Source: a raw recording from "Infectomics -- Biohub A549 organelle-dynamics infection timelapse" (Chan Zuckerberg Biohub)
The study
An archive of live A549 human lung adenocarcinoma cells carrying fluorescent reporters, imaged in 3D over time on Mantis, a combined label-free and light-sheet fluorescence microscope, with and without virus. With this marker there are 45 dengue fields (five wells) and 9 uninfected fields (one well).

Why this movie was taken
It is one field of well A3, dengue virus at MOI 5, from a systematic collection; it was not chosen for what it shows and may be uneventful. Left: fluorescence, green = TOMM20 (mitochondria), magenta = pAL40 (viral infection reporter). From general knowledge, not the record, such flavivirus sensors are anchored in the endoplasmic reticulum and move into the nucleus once the viral protease cuts them. Right: label-free phase of the same field, one plane. 67 frames, 30 min apart, 4 to 37 h after infection (taking the archive's hours post perturbation as the first frame); 0.227 µm per pixel. Fluorescence is a projection that may miss part of the cells' depth, reduced in size, with gamma 0.7 and fixed contrast; the brightest parts can saturate. Bleaching, drift and focus are uncorrected. Fields of one well can overlap, so are not independent replicates.

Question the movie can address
What happens over time to the reporter signal, the mitochondria and the cells' shape and number in this dengue-treated field, and does it differ from uninfected fields?

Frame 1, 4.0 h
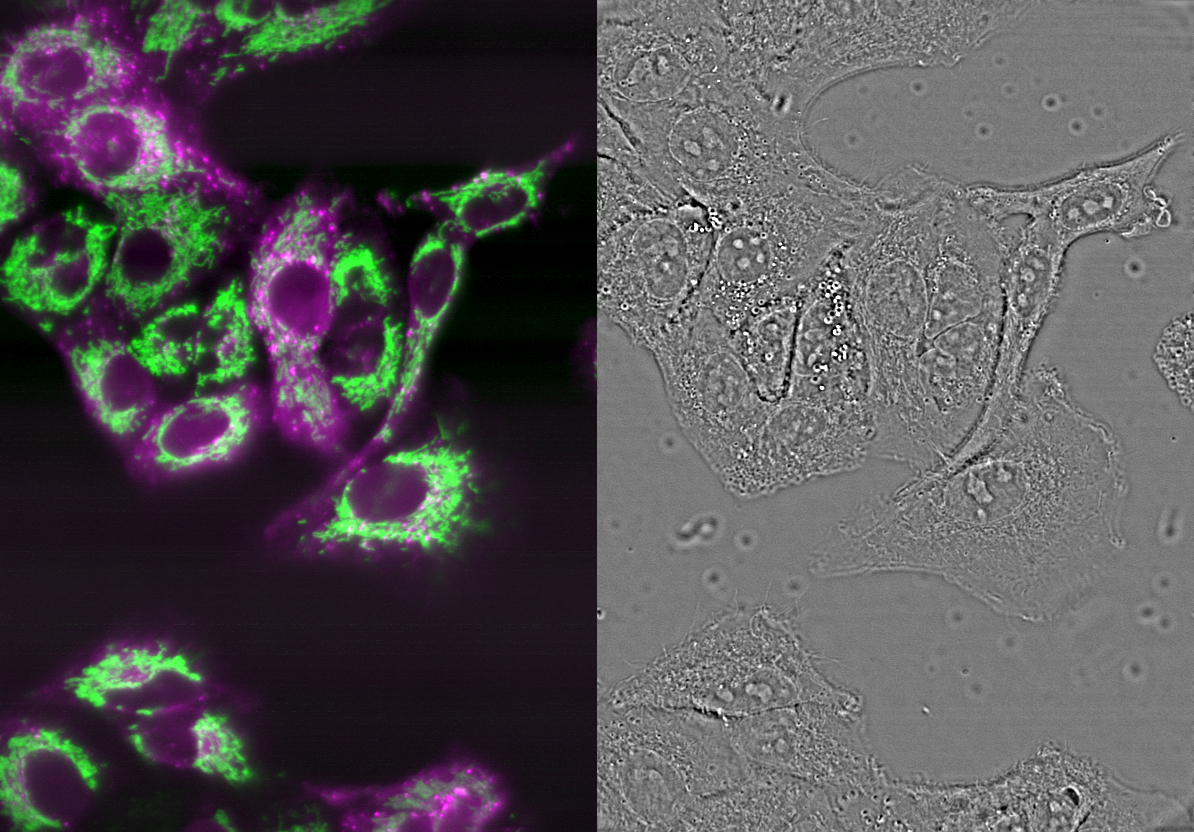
These A549 lung epithelial cells are living in loose adherent islands, and the experiment asks how dengue virus changes them. Dengue enters by endocytosis, and its RNA is translated and copied on remodelled endoplasmic reticulum (ER), where the viral protease NS2B-NS3 cuts the polyprotein. If pAL40 works like other flavivirus sensors, that protease should free it from the ER to collect in nuclei. TOMM20, in the outer mitochondrial membrane, reports the shape of a network that constantly fuses and divides. Other work does not settle which way dengue should push it: elongation has been described, but dengue protease can also cut mitofusins and impair fusion [PMC4696832].

At 4 h the cells look healthy: they are flat and spread, with distinct nucleoli and thin lamellae reaching into open space. Mitochondria form threads and denser meshes around the nuclei, with separate filaments visible in the looser networks. Two narrow cells within the upper island hold many refractile droplets or vacuoles, whose cause is unknown.

Reporter level differs widely between cells. It fills the cytoplasm, with bright puncta, in the elongated central cell, and is faint in some neighbours. Several nuclei already carry a diffuse haze, while one is nearly dark. Nuclei hold about half the signal of their surrounding cytoplasm, as they do in uninfected fields, so this haze is baseline leakage or overlying signal rather than cleavage. A later rise in nuclear relative to cytoplasmic signal within the same cell would be the more telling sign.

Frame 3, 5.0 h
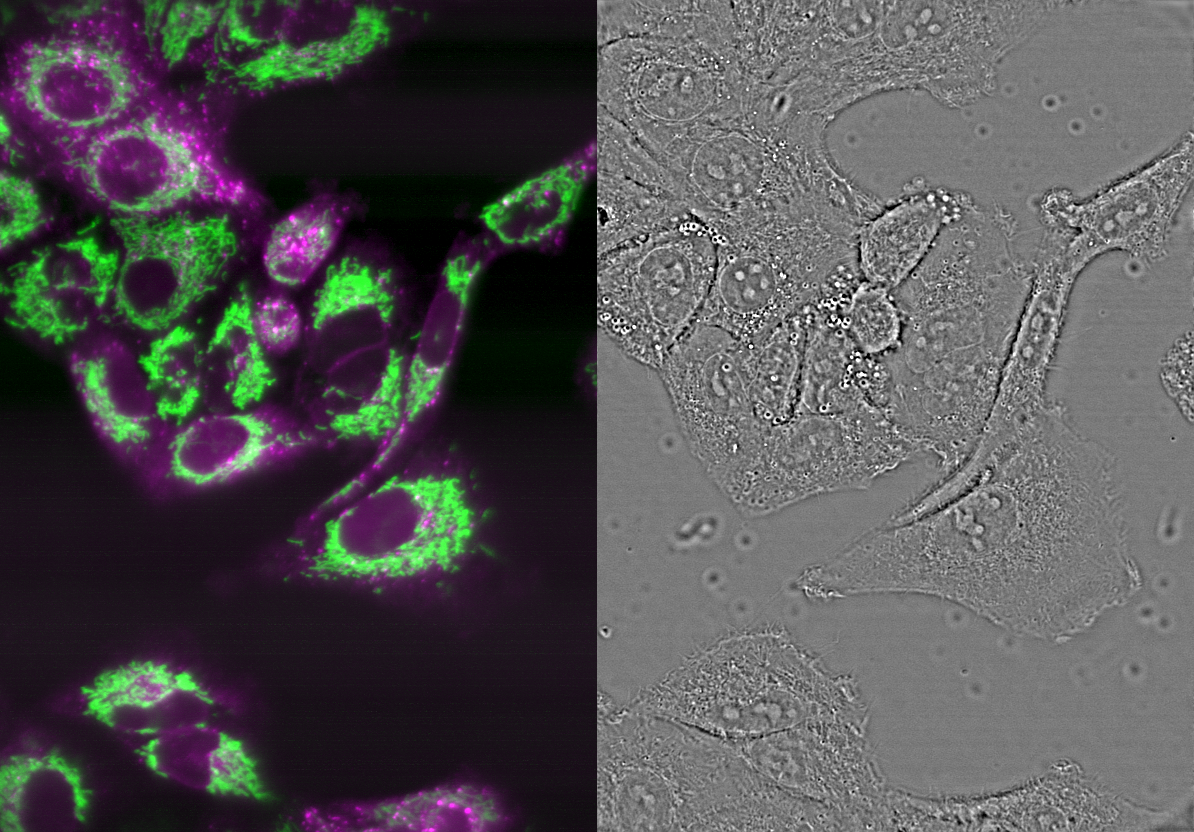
The reporter-rich central cell has probably gone through mitosis within the hour. It was spread at 4.0 h, had pulled in to a compact round body by 4.5 h, and at 5.0 h two smaller bodies lie side by side, each carrying mitochondria and reporter. Rounding comes from loosened adhesions and a stiffened cortex, which make room for the spindle. Chromosomes are not resolved, and the bodies are unequal with small blebs on the larger, so a death-related split is not excluded; respreading of both would settle it. Division would show that this cell was still cycling after virus exposure.

The neighbour beside it, with two closely apposed nuclei, flattens into the vacated space. At the island's edge, the narrow cell and its partner stretch apart while staying joined.

Reporter does not clearly shift into interphase nuclei, and mitochondria remain thread-like elsewhere. Mitosis itself opens the nuclear envelope, so nuclear signal in these daughters will be weak evidence for cleavage.

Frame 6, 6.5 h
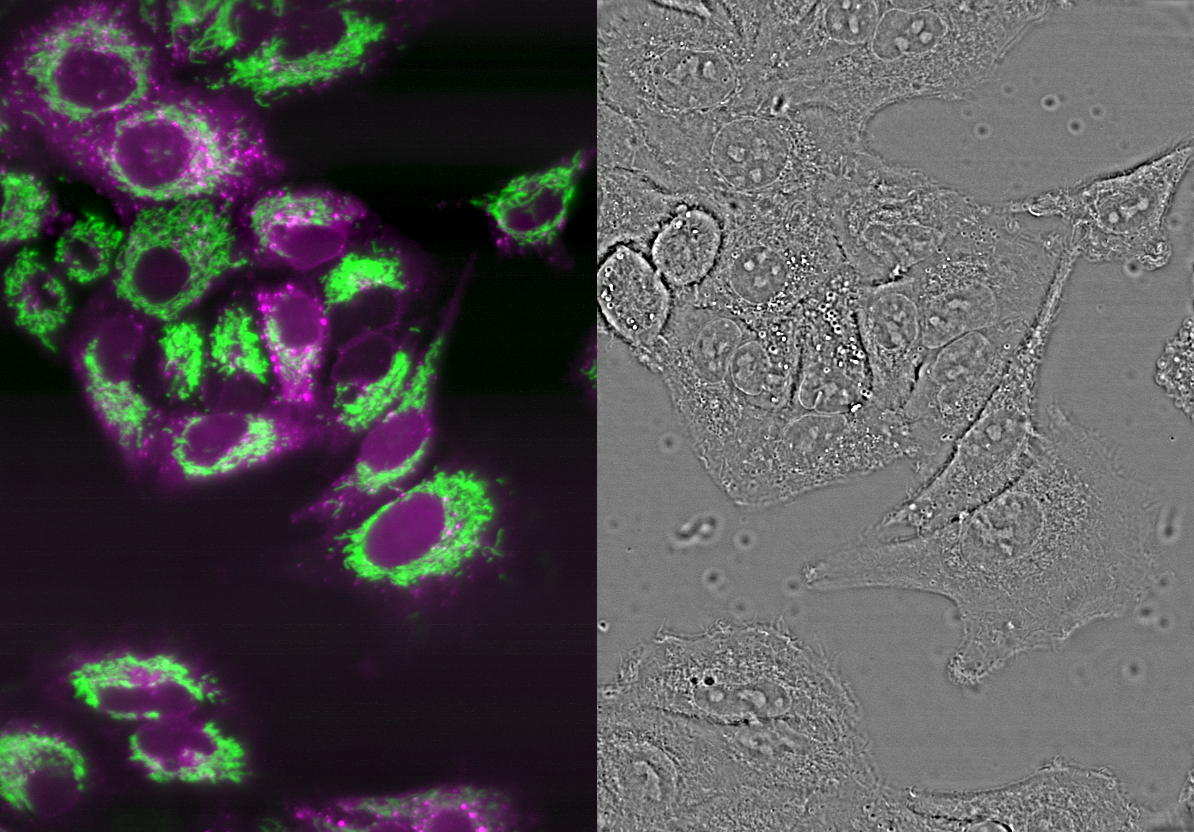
The central division is now settled: both small bodies flatten between 5.5 and 6.5 h into spread cells, each with one nucleus and threadlike mitochondria around it, so the death-related alternative can be dropped. A second cell, at the far edge of the island, follows. It is still spread at 5.5 h, round at 6.0 h and a touching pair at 6.5 h. Its mitochondria scatter as short pieces while it is round; in other cells, mitotic kinase CDK1 activates the fission protein Drp1, which helps share mitochondria between daughters. Both cells therefore kept cycling after virus exposure.

The narrow cell broadens and its nucleus slides away from its partner, leaving a thin tether, while the large cell beside it pushes out a new protrusion.

Reporter in the first daughters' nuclei is probably trapped as the envelope re-forms. Nuclei of the narrow and large cells look slightly brighter, but flattening could contribute. In the cell with two apposed nuclei, reporter outlines dark nuclei, consistent with uncleaved sensor in the nuclear envelope and ER.

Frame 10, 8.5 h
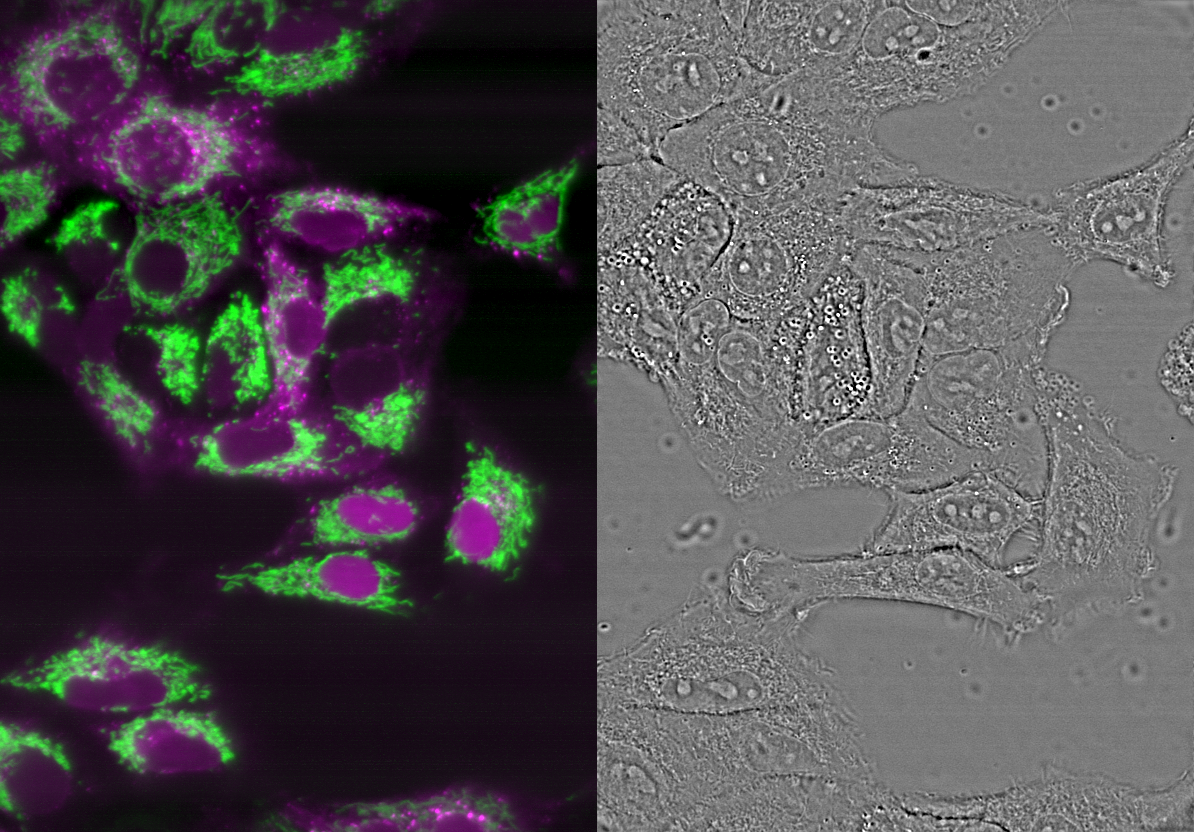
The large cell beside the narrow one divides, and its reporter behaves like a soluble protein that is actively imported into nuclei. At 7.0 h reporter fills its nucleus. By 7.5 h that pool has dispersed and nucleoli have faded in the still-spread cell, consistent with breakdown of the nuclear envelope. Two rounded daughters on retraction fibres follow at 8.0 h, and at 8.5 h both are spread with strongly reporter-filled nuclei. Such concentration suggests import, so my earlier idea of trapping during envelope re-formation is insufficient here.

The narrow cell withdraws its tether by 8.0 h and, without dividing, its nucleus keeps brightening while cytoplasmic reporter fades, staying bright after it spreads again. Uninfected cells keep nuclei dimmer than cytoplasm at this time, so leakage is a poor explanation and protease cleavage is the likelier one. A similar ER-anchored sensor in other dengue-infected cells starts to enter nuclei at about 8 h [PMC9640912]. The cell with two apposed nuclei keeps them dark, so the response is uneven.

The island-edge daughters have respread, one full of refractile droplets or vacuoles. Mitochondria remain threadlike in most other cells.

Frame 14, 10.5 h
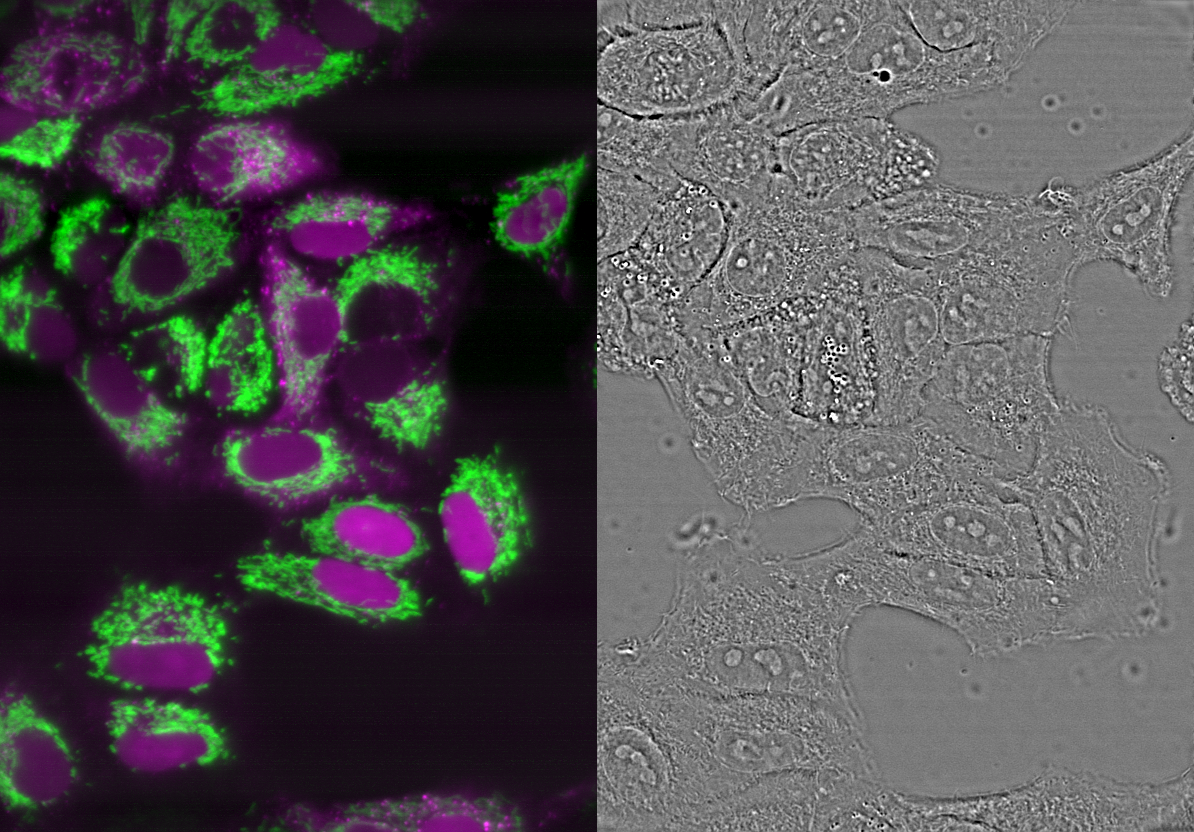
A fourth cell divides, and it separates mitosis from nuclear filling by the reporter. This reporter-rich cell in the upper island is spread but has lost its distinct nucleoli by 9.5 h, is two small, blebbing bodies at 10.0 h, and by 10.5 h has two respreading daughters. Unlike the earlier large cell's daughters at the same stage, these keep much reporter in the cytoplasm, so envelope breakdown alone does not fill nuclei. More of their sensor is probably still anchored to the ER. Its neighbour has drawn in its margins and blurred its nuclear outline at 10.5 h, perhaps entering mitosis too.

Reporter also becomes more nuclear in undivided cells: it brightens in nuclei of the lower pair and the cell above the narrow one, where cytoplasmic puncta fade. Across the field a typical nucleus now matches its cytoplasm, having held about half as much at 4 h, whereas nuclei in uninfected fields are still at about 0.6. Steady baseline leakage therefore does not account for the shift, which strengthens the cleavage reading. The two apposed nuclei stay dark.

Below, spreading cells meet the island and enclose a gap. Mitochondria remain largely threadlike, with no clear field-wide remodelling.

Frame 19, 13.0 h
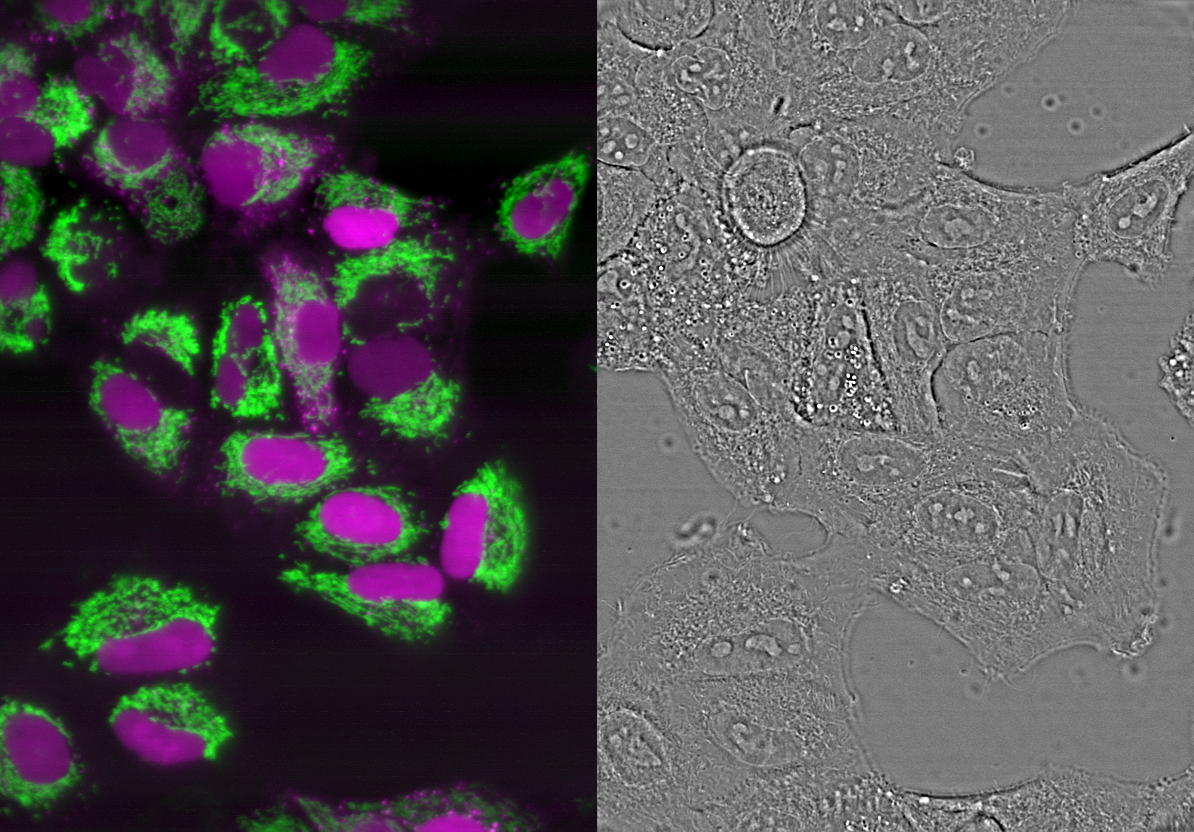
Reporter is now accumulating in nuclei across much of the island during interphase, as expected if a growing share of sensor is being cleaved and imported. The clearest case is the cell at the upper right of the island, one daughter of the 5.0 h division. Its nucleus stayed modest for about six hours after that mitosis, then goes from moderate to very bright by 12.0–13.0 h while its reporter-rich cytoplasm fades, so the filling belongs to interphase and not to mitotic exit. The fourth division's daughters, which kept reporter in the cytoplasm at 10.5 h, also brighten in their nuclei, one more than the other. Uninfected cells show no such rise over the same hours, so simple leakage is unlikely.

The two apposed nuclei now differ: one gains a uniform haze while the other stays dark. A border runs between them, so they probably belong to two cells, not one as I wrote.

The cell suspected of entering mitosis splits at 11.0 h and its daughters respread. Another cell rounds on retraction fibres at the lower field edge at 12.0 h, probably also in mitosis, though the edge hides the outcome. A third, with a dark nucleus until 12.0 h, loses its mitochondria-free nuclear space at 12.5 h and rounds by 13.0 h. The enclosed gap narrows, and mitochondria stay threadlike in most spread cells.

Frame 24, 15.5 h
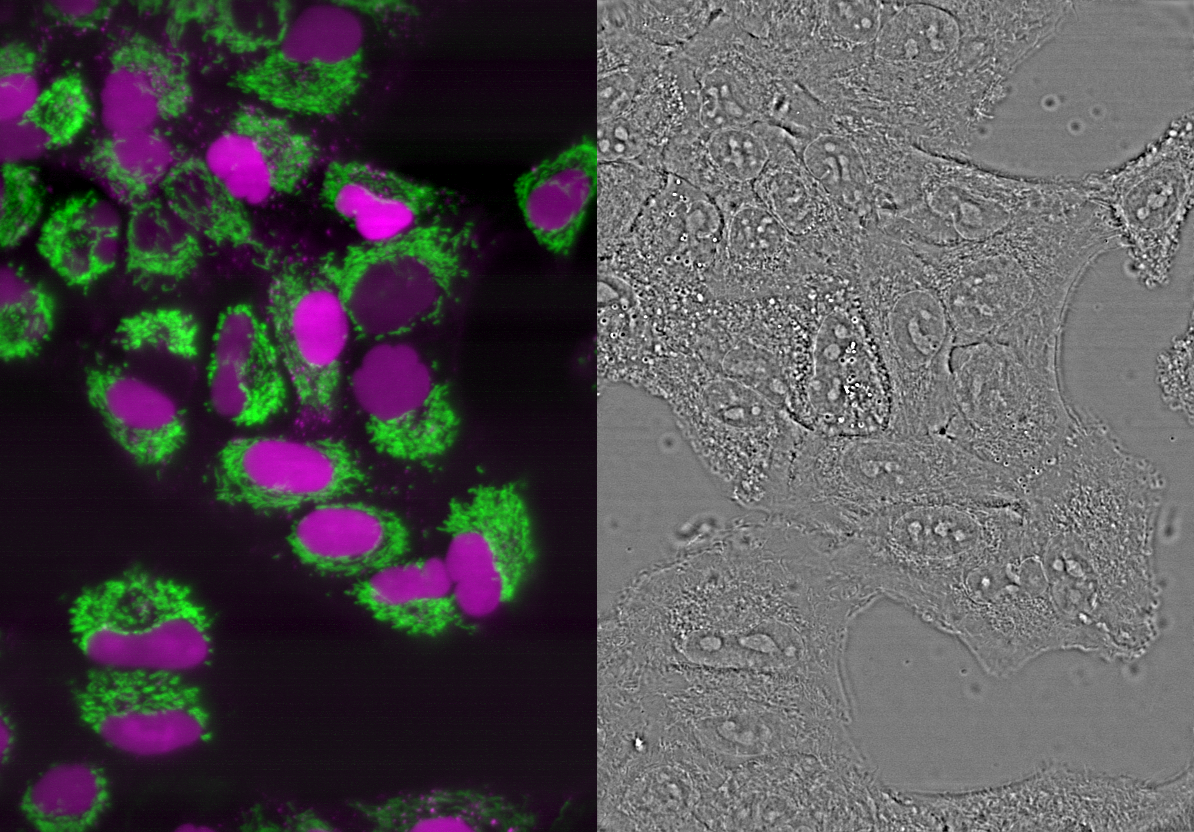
Sensor release now plays out within single interphase cells. The slender cell beside the two apposed nuclei, the other daughter of the 5.0 h division, keeps its shape and never rounds, yet its nucleus goes from moderate to intense between 13.0 and 15.5 h as reporter thins in its cytoplasm. It fills some two hours after its sister, so even sisters do not switch together. An upper-island neighbour fills in the same way. This paired loss and gain fits protease cleavage followed by import better than altered expression, and uninfected nuclei stay dimmer than their cytoplasm throughout, which argues against leakage.

The rounded cell divides by 13.5 h, and two hours later its daughters' nuclei remain dim, more evidence that mitosis alone does not load them. Two more cells, at the lower margins, round and divide around 14.0–14.5 h, so proliferation continues. The darker apposed nucleus gains a faint haze.

Several reporter-filled nuclei now become indented or lobed, with mitochondria massed beside the concave side in the lower cells. In other flavivirus work, perinuclear replication compartments and cytoskeletal rearrangement deform nuclei; that is possible here, but crowding or migration could contribute. Mitochondria remain mostly threadlike.

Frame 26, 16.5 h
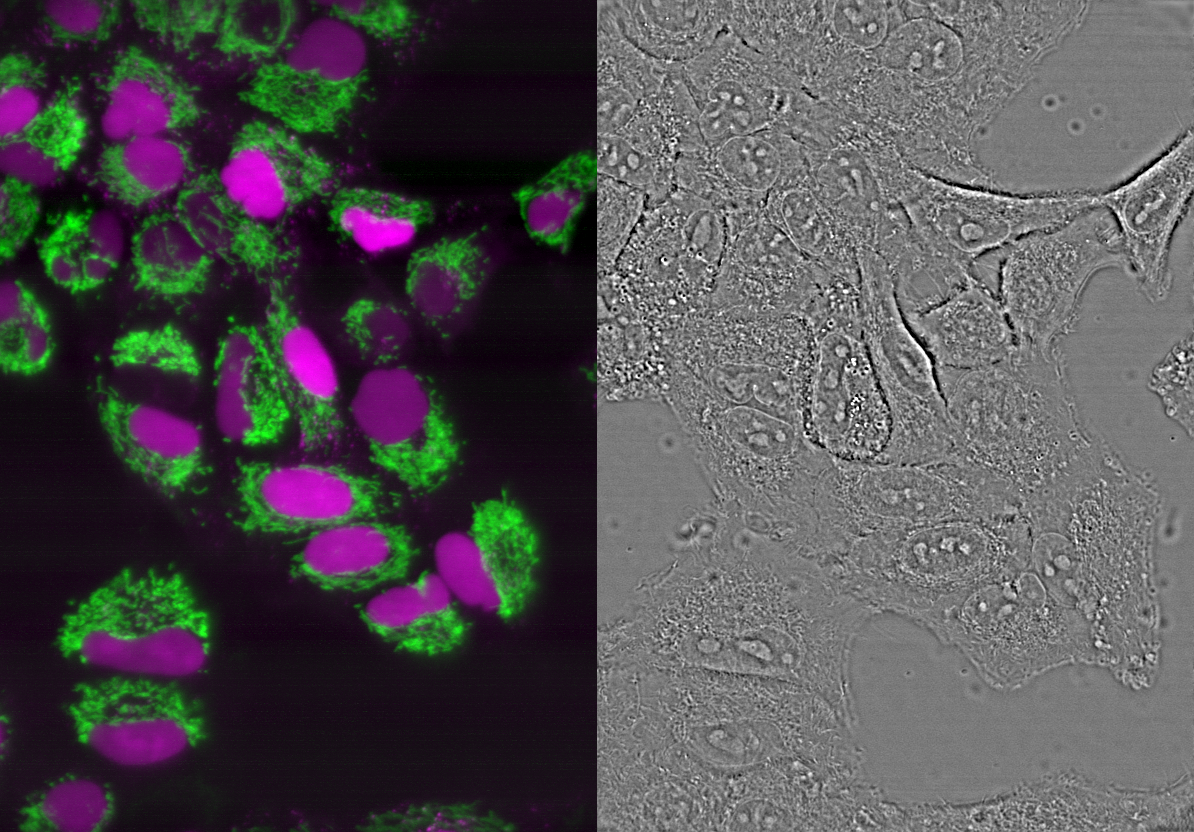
The less reporter-filled of the two apposed cells divides while its partner stays in interphase, confirming they are separate cells. At 16.0 h it has drawn in from its neighbours on retraction fibres, its nuclear space is gone, its mitochondria are scattered as short pieces and reporter is spread through the cell. By 16.5 h it is two flattening daughters, each with mitochondria to one side of a dim nucleus. The faint signal is probably the small soluble pool re-imported as envelopes re-form, so even a weakly loaded parent does not yield bright daughters.

This division coincides with remodelling nearby: the slender cell narrows and tilts, its still-bright nucleus elongating with it, while the cell above and its outer neighbour thin into a taut arc. The folded nucleus in that upper cell changes shape within 30 min, so traction or squeezing probably contributes to the indentations I linked to possible replication compartments.

Elsewhere, the most reporter-filled nuclei stay intense, one in the upper island brightens modestly, and interphase mitochondria remain threadlike.

